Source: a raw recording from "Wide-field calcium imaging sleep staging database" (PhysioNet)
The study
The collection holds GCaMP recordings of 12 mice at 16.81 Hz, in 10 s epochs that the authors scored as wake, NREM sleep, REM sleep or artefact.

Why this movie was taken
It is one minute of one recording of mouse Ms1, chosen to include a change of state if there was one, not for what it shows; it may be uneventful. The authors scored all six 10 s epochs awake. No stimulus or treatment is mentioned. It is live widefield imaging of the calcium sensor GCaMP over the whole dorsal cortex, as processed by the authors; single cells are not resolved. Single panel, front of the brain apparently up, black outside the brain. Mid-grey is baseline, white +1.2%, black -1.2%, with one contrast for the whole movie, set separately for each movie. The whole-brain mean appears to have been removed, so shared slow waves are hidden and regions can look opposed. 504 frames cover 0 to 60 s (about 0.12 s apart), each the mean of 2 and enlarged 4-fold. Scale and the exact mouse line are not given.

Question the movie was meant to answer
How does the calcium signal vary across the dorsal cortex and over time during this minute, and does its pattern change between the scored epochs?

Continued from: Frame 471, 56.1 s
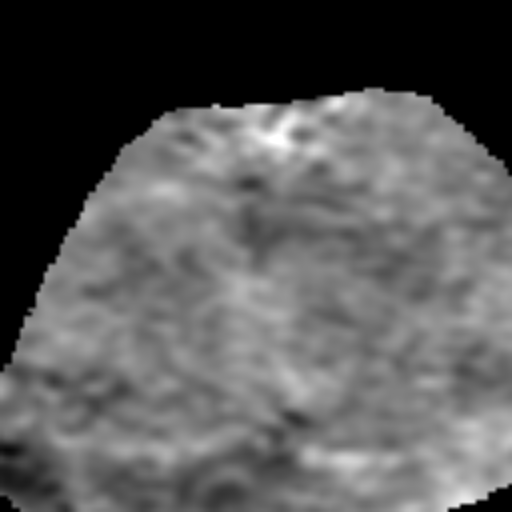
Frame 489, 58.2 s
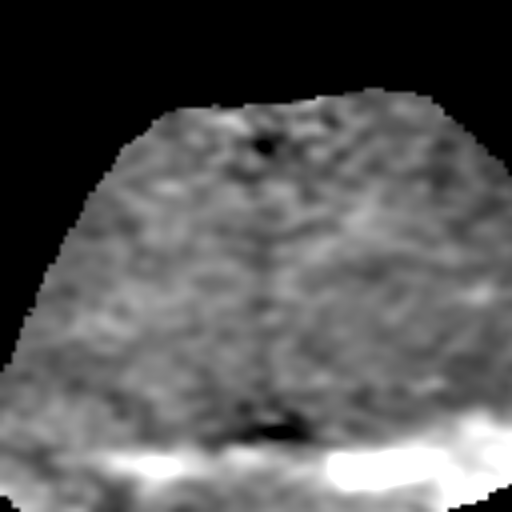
Lateral frontal cortex of the awake mouse activates for about a second and then subsides. A patch in one hemisphere, growing since 56.0 s, is strongest at about 0.6% at 56.8 s, with a broader, weaker partner across the midline. It fades by 57.5 s and is gone by 57.9 s. Its smooth, paired form fits brief firing of motor neurons coupled through callosum or thalamus, with calcium then cleared. Central sensorimotor cortex behind the stronger patch is slightly raised with it, while the opposite side stays slightly low throughout, so contrast alone does not explain the patch, although its one-sidedness and its timing soon after the movement leave some doubt.

From about 56.9 s a thin dark line replaces the pale midline strip. So narrow a reversal favours sagittal sinus blood or movement over retrosplenial firing. The straight back band intensifies through 58.2 s as the adjoining midline patch darkens, and the back corner that had stayed dark returns to the mean by 58.2 s, as if the brain were resettling. The cortex between returns to weak mottling, consistent with continued wakefulness.

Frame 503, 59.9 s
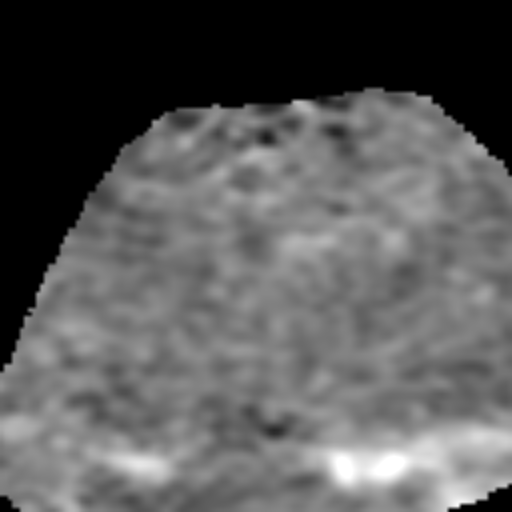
The awake cortex ends the minute in weak, patchy activity, with no region dominating for long, after one last brief disturbance. At 58.4 s an irregular dark patch with sharp edges covers lateral frontal cortex of one hemisphere, the back midline patch is at its darkest, and central cortex of the other hemisphere is slightly raised. The frontal patch is gone by 58.8 s. Like the pulses near 52 to 54 s, this probably reflects a small movement shifting tissue or vessels; the central rise may be sensorimotor input or mean subtraction.

A faint frontal rise opposite that patch at 58.8 to 59.0 s barely exceeds the mottling, so it is weak evidence of renewed motor firing. The back band weakens by 59.0 s, partly recovers at 59.3 s and fades again, too unsteady for slow blood volume alone.

Second-to-second patterns recur and dissolve throughout the minute, but on top of a slower change: central sensorimotor cortex was above the mean around 3 to 5, 9 and 53 to 55 s, and on average below it for about 43 s between. The sharpest movement-like edges lie near the start and end, so active and quieter wakefulness may have alternated, without sleep.

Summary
The awake mouse cortex moves through brief regional patterns on top of one slow change, probably as thalamic, callosal and local recurrent input recruits neurons and GCaMP reports the calcium that enters. From weak mottling (0.0 s), a one-sided, probably sensorimotor burst (2.6 s) opens a front-low, centre-high pattern that lasts to about 6 s, with the central rise changing hemisphere near 4.5 s, and returns at 8.9 to 9.8 s. Central sensorimotor cortex then falls below the brain-wide mean and stays there on average for about 43 s, deepening and partly lifting every few seconds, while medial frontal cortex is mostly raised, most around 34 to 36 s and at 47.0 s. A brief jolt at 27.9 s, probably a movement, interrupts this. The central low starts to lift from 51.0 s, just before sharp midline, frontal and back-margin changes (51.5 to 53.7 s) that probably reflect movement. Central cortex is raised on both sides until 54.9 s, lateral frontal cortex rises at 56.8 s, and mottling returns by 59.9 s.

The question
The movie answers this partly. It clearly shows variation across cortex and time: compare the one-sided patch at 2.6 s, the frontal low at 9.4 s, paired sensorimotor lows at 34.0 s, frontal activation at 47.0 s and the central rise at 53.7 s. Patterns differ between epochs, most of all between the first, the four middle ones and the last, but the two large reversals come at about 9.7 s and 51 to 52 s; the first falls near a boundary, the second does not, and both lie within scored wakefulness. The movie cannot show how sleep differs. Mean removal hides shared waves and makes highs and lows relative. Earlier work from this laboratory corrected GCaMP for haemoglobin absorption and imaged a field reaching from olfactory bulb to superior colliculus (PMC5648115); if that holds here, the straight back band may lie behind the cortex. Body movements can shift the brain relative to the skull (PMC12119086), which fits the sharp edges at 51.8 s.

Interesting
1. Central sensorimotor cortex stays low from about 10 to 52 s, between periods with a raised centre. In another awake minute and a mainly REM-sleep minute of this mouse the longest such run was under 9 s. Quiet wakefulness between bouts of movement could explain it, but most abrupt jolts in the other awake minute brought no central rise, so I am sure of the low and unsure of the cause. Body and pupil tracking, and the same analysis without mean removal, would test it.

2. Between about 29 and 51 s sensorimotor lows lead frontal rises by roughly 0.4 to 0.7 s. A drop in sensorimotor firing could precede frontal recruitment, or a shared slow wave could reach the areas in turn. Mean removal alone does not create a delay, so I am moderately sure of the order. Lag analysis over many minutes, then unilateral inactivation, could test this.

3. The frontal rise favours one hemisphere, but its one-sided part is a straight, sharp-edged strip that turns dark during the 51.8 s disturbance; other recordings of this mouse lack the bias. A vessel, suture or movement therefore probably contributes, and the back band fades as the strip brightens. A calcium-independent fluorescence control and sinus masking would separate these from firing. The pale midline strip likewise stands out mainly because its flanks darken, so it says little about competition between medial and sensorimotor networks.

